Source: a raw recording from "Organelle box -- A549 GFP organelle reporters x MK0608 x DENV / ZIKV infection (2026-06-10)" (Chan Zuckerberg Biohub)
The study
Live A549 human lung adenocarcinoma cells, each well carrying one GFP organelle marker and one mCherry virus reporter, are filmed with or without dengue (DENV) or Zika virus, and with MK-0608 (a chemical inhibitor that blocks viral genome replication) or its solvent DMSO.

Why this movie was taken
It is one field of well D2 (dengue virus plus 30 uM MK-0608; 16 fields), to be compared with uninfected and DMSO wells. Fields may overlap and are not independent replicates. Top left: GFP-TOMM20 (mitochondrial outer membrane), maximum projection that may not span the whole cell depth. Top right: label-free phase, one plane. Bottom left: mCherry pAL40, a DENV infection sensor; from general knowledge, not the record, such sensors are anchored in the endoplasmic reticulum and move into the nucleus when cut by the viral protease. Bottom right: merge, GFP green, mCherry magenta. Four frames, at 0, 6, 12 and 18 h after the first; filming began a few hours after virus addition (dose not given). 0.352 µm per pixel; gamma 0.7, fixed contrast, bright parts can saturate; no bleaching, drift or focus correction. Cells can move, divide or detach unseen between frames.

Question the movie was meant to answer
With virus and MK-0608 both present, do the sensor's location, the mitochondria or the cells change over 18 h, and if so, how and when?

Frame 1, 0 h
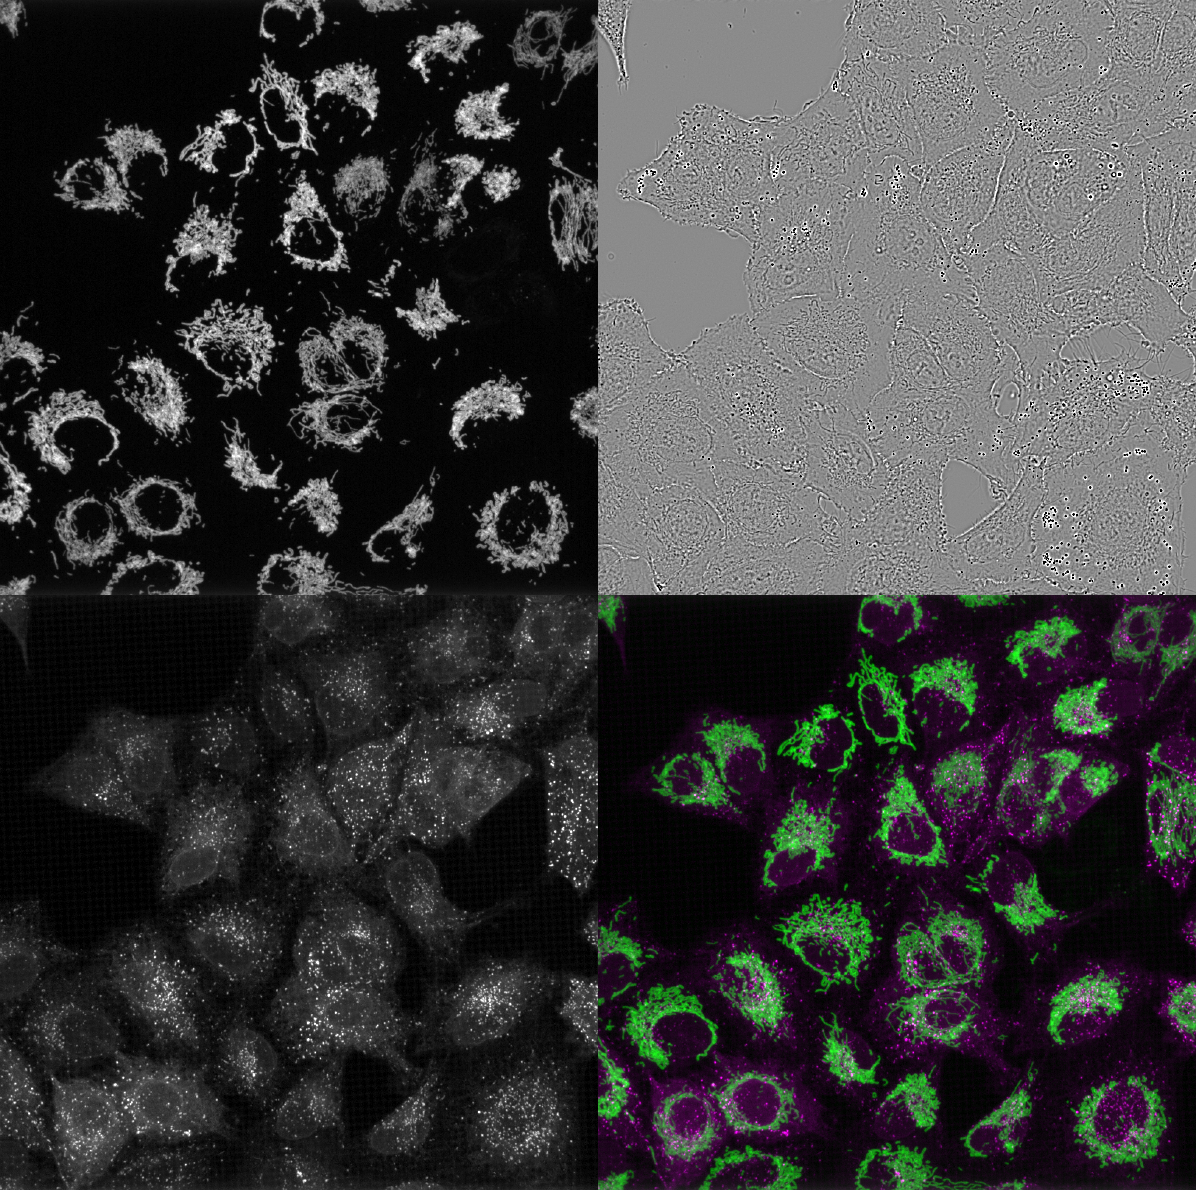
These A549 lung epithelial cells are spread and attached, and no cell yet shows the strong nuclear sensor signal expected of established dengue infection. Dengue normally releases its RNA into the cytoplasm, where ribosomes at the ER translate it into a polyprotein. The viral NS2B-NS3 protease helps cut this up, and the NS5 polymerase then copies the genome on remodelled ER membrane. MK-0608, a nucleoside analogue, should stop that copying but not translation of incoming genomes, so any early protease would probably be too scarce to cut much sensor. The experiment asks whether that block holds for 18 h and spares the mitochondria, which dengue is known to reshape in other studies.

The pAL40 sensor is mostly a cytoplasmic haze with many bright puncta, often clustered beside the nucleus. The puncta may be mCherry held in lysosomes, since it resists acid and degradation, or sensor aggregates. A few nuclei stand out faintly, which could be baseline leakage or overlying cytoplasm. TOMM20 outlines mostly tubular mitochondria that ring the nucleus or cap one side of it, with shorter pieces at the periphery; a few cells express little of the marker. Phase shows a cohesive sheet with open gaps, and some cells hold refractile granules, possibly lipid droplets or vacuoles. Which cells took up virus cannot be told.

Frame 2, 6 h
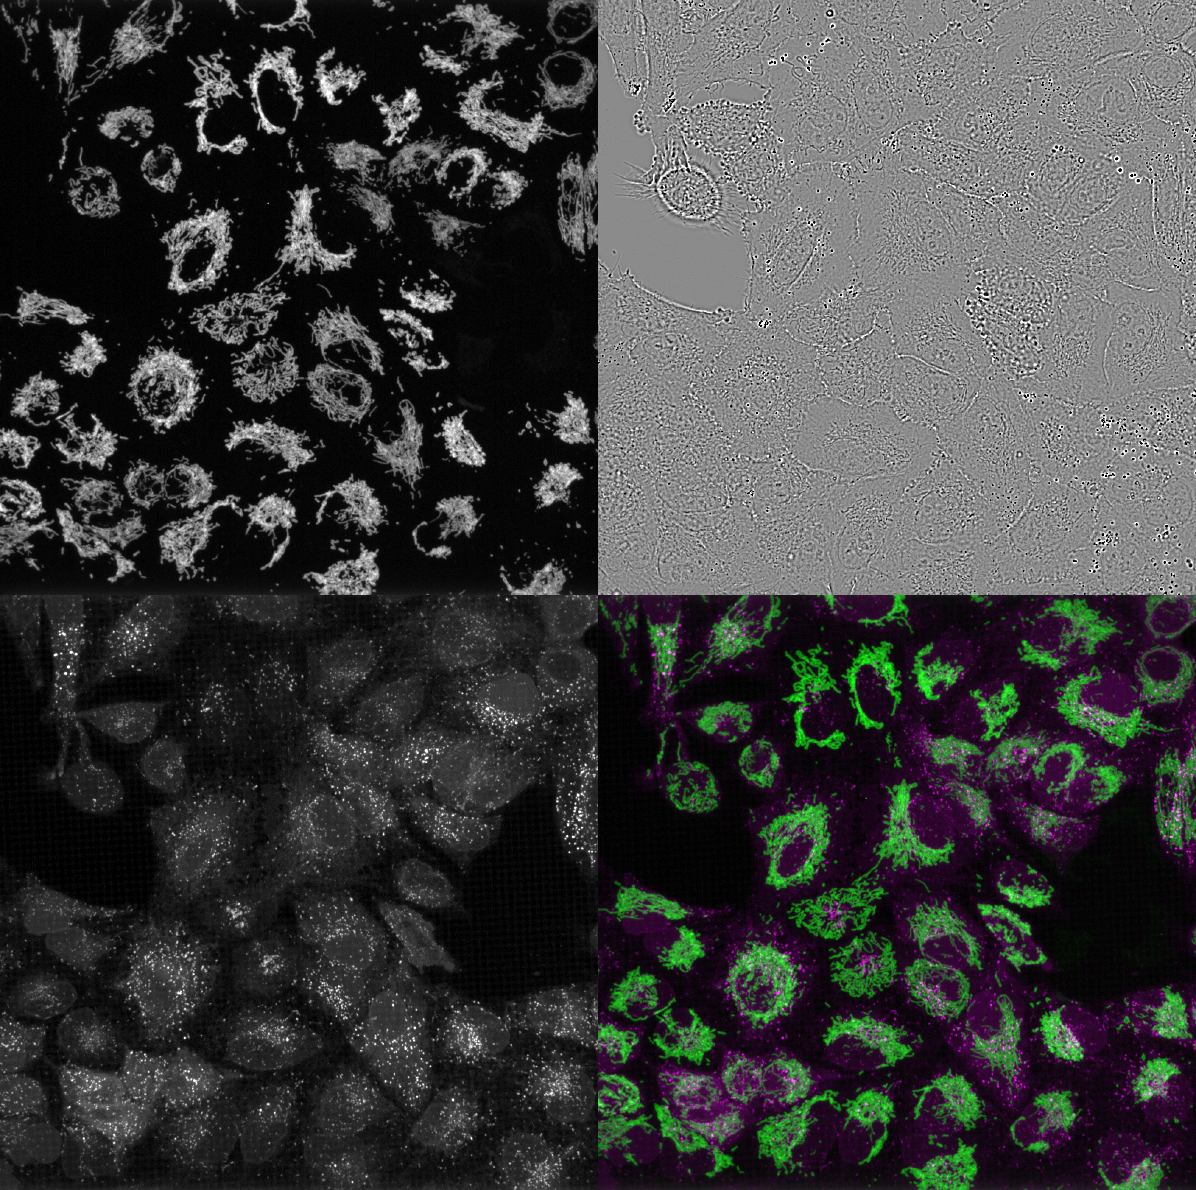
The cells keep migrating and filling space, while viral protease has at most begun to cut the sensor. The small gaps in the sheet have closed, the large one has shrunk, and more cells occupy the field, through immigration, division or both. A compact cell at the gap edge trails retraction fibres and a sensor-filled tether; it may be pulling in, migrating or near division.

pAL40 stays mostly in cytoplasmic haze and puncta. Several nuclei now show as smooth discs. Most barely exceed their cytoplasm and resemble faint nuclei in uninfected wells, so they may be leakage or cell thickness; the clearest, near the upper edge, is about twice its surroundings and could be early cleavage. In two infected fields given only DMSO, roughly half or more of the sensor-bearing cells already have filled nuclei by this time. The low signal here therefore probably reflects MK-0608 slowing protease build-up rather than a lack of infection, although the comparison rests on one well per condition. Some cells seen in phase lack both markers and cannot report infection.

Most mitochondria remain tubular, arguing against widespread fragmentation. Two neighbouring, coarsely granular cells have short, thick TOMM20 pieces, probably stress local to that pair, since their sensor shows no nuclear shift.

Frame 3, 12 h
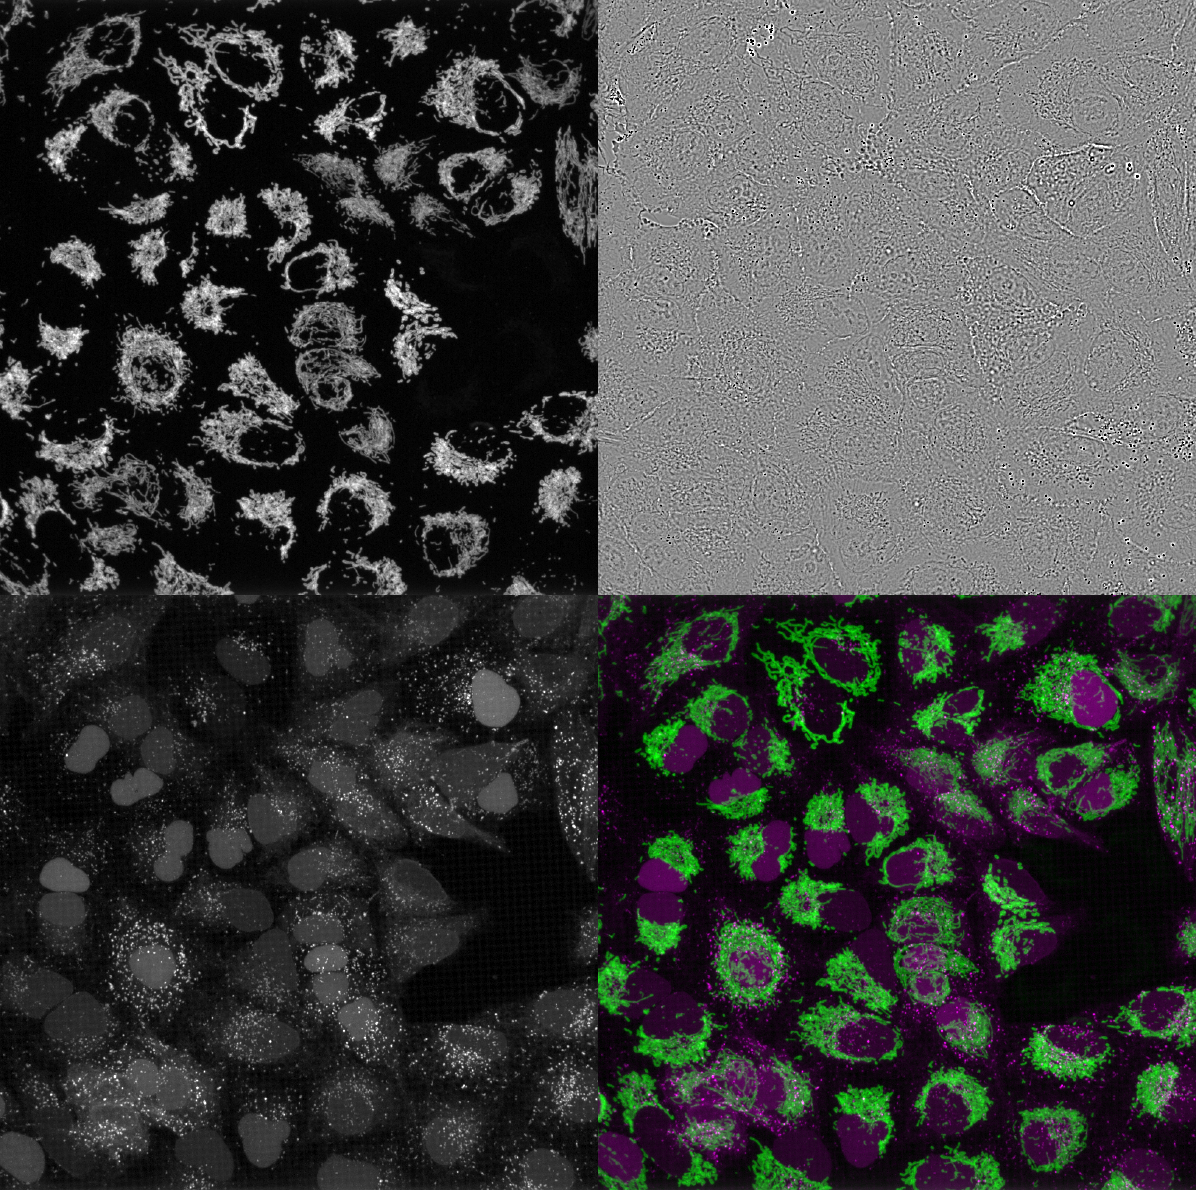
The pAL40 sensor has moved into the nucleus in many cells between 6 and 12 h, so viral protease is probably cutting it despite MK-0608. Nuclei now stand out as smooth, filled shapes over dim cytoplasm while the field's total sensor signal is unchanged, which points to relocation rather than higher expression. Two probably traceable cells, one ringed by mitochondria and one near the upper edge with a cap of puncta, gained bright nuclei. The second rose from about twice to about ten times its cytoplasm, so its faint disc at 6 h was probably early cleavage.

Uninfected wells, with or without MK-0608, keep the sensor cytoplasmic at this time, so neither the drug, crowding nor baseline leakage explains the shift. Infected DMSO fields have nearly all converted. MK-0608 thus seems to delay the protease signal without preventing it, through incomplete polymerase block, protease made from incoming genomes, or both. Several neighbours, including the granular pair, still keep the sensor cytoplasmic.

Mitochondria remain mostly tubular, in rings and one-sided caps much like those at 0 h. Some nuclei are indented or bilobed around the organelle mass, but uninfected wells show the same shapes, so this need not be viral. Only small clefts remain in the sheet, with no obvious mass death.

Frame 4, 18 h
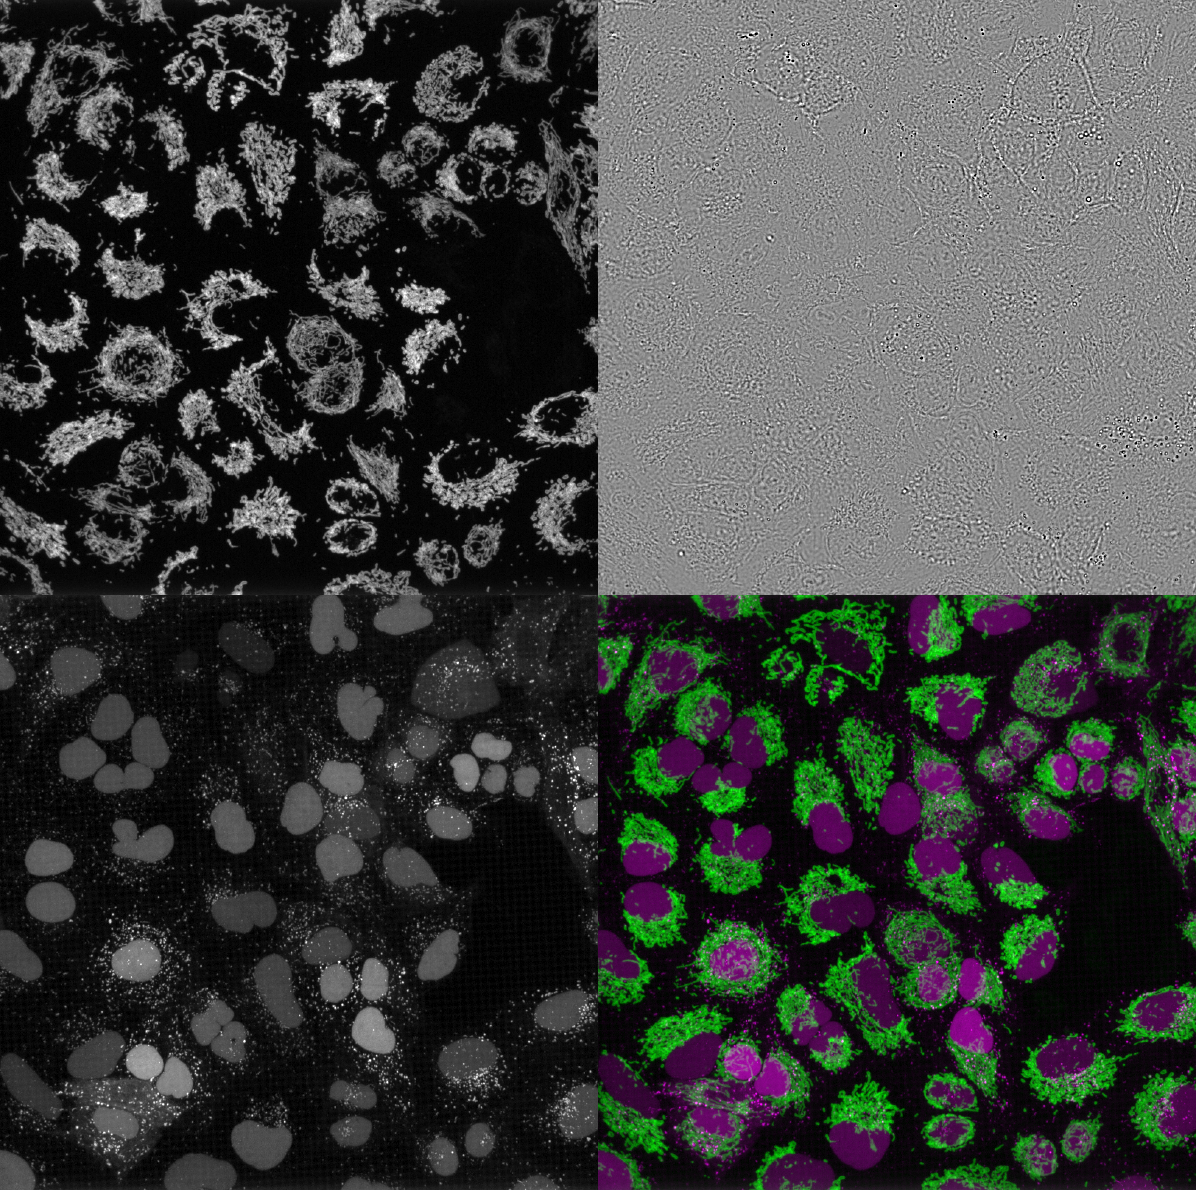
Sensor relocation has spread to nearly every cell that clearly expresses pAL40: nuclei are smooth and filled while cytoplasmic haze has faded, leaving mostly puncta. Late converters include cells in the spindle-shaped group beside the marker-poor patch, and probably the granular pair, both now with nuclear sensor. The mitochondria-ringed cell kept its bright nucleus with no sign of division, so mitosis is not required for this state. Because uninfected wells still hold the sensor in the cytoplasm at 18 h, even with MK-0608, the near-universal conversion depends on infection and implies that most reporting cells in this field were infected. Infected DMSO cells reached a similar state roughly 6 h earlier, so at this drug dose the block acts as a delay.

Several cells probably divided, as small, paired cells now carry nuclear sensor and their own mitochondrial rings. One large, sharply outlined cell has diffuse sensor throughout and no visible nucleus. It lies near where the upper-edge cell had its bright nucleus at 12 h, so it may be that cell, with its nuclear envelope opened for division; an uncleaved neighbour cannot be excluded.

Mitochondria remain largely tubular, often as crescents beside lobed nuclei, with shorter rods in some cells; the granular pair's mitochondria look less broken up than before. Neither widespread fragmentation nor mass death accompanies the shift, and the last clefts in the sheet have closed.

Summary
Dengue RNA is translated at the ER into a polyprotein that includes the NS2B-NS3 protease, and MK-0608 should block genome copying but not this first translation. The pAL40 sensor is understood to stay at the ER until that protease frees it to enter the nucleus. At 0 h the sensor was cytoplasmic haze and puncta. At 6 h a few nuclei showed faintly, mostly too weakly to separate cleavage from leakage. By 12 h many nuclei were filled while neighbours kept cytoplasmic sensor, and by 18 h nearly every clearly expressing cell had nuclear sensor and little cytoplasmic haze. Automated counts of filled nuclei were about 2, 5, 26 and 55, while total sensor signal barely changed, so the sensor relocated. This staggered redistribution fits cells crossing a protease threshold at different times, though the frames do not show protease itself.

The sheet meanwhile closed its gaps and gained cells, probably by migration and division. Mitochondria stayed mostly tubular, in the rings and crescents already present at 0 h. No mass death was evident, although weak phase contrast at 18 h could hide modest loss.

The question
The sensor's location clearly changed: cytoplasmic at 0 h, mostly ambiguous at 6 h, nuclear in many cells at 12 h and in nearly all expressing cells at 18 h. One uninfected field with MK-0608 and one with DMSO kept it cytoplasmic for all 18 h, so the change depends on virus. In two infected DMSO fields, half or more of the cells had converted by 6 h and nearly all by 12 h. MK-0608 therefore appears to delay the signal by roughly 6 h without preventing it, a comparison resting on one well per condition and 6 h sampling. A similar ER-anchored sensor began to move about 8 h after dengue infection and stayed put in mock-infected cells (PMC9640912).

Mitochondria did not change in a way attributable to virus: their network length held steady and resembled that in uninfected cells. The cells filled most gaps by 12 h, closed the sheet by 18 h and remained attached.

The movie cannot say whether the late protease comes from residual genome copying or from incoming genomes. Incomplete block is plausible, since half-effective doses of 5–15 µM are reported across flaviviruses (PMC4862633), not far below the 30 µM used.

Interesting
1. Many nuclei are indented or bilobed at 12 and 18 h, with mitochondria or puncta packed into the hollow. Uninfected wells show the same lobed nuclei around puncta clusters, so they are probably a trait of these cells made easier to see once sensor fills the nucleus. Confidence is moderate; a DNA dye with NS3 staining, comparing lobing in infected and uninfected cells, would test for a smaller viral effect.

2. Clusters of small, unequal nuclei appear at 18 h, notably four near the marker-poor patch, each with mitochondria around or beside it. Two adjacent mitochondrial rings lay near there at 12 h, so two ordinary divisions may explain the four; a faulty multipolar mitosis is possible. The cell with diffuse sensor may be dividing too: in a DMSO well, a similar cell marked by a bright inclusion was followed by a pair of nuclei. Confidence is low; imaging every 10 minutes with labelled chromatin and membrane would tell.

3. Bright sensor puncta persist while the haze empties into nuclei, suggesting a pool the protease cannot reach, perhaps mCherry in lysosomes or aggregates. Uninfected cells hold the same puncta, so infection does not create them. Confidence is moderate that the pool is separate but low on its identity. LAMP1 staining and blots for cleaved sensor would help.

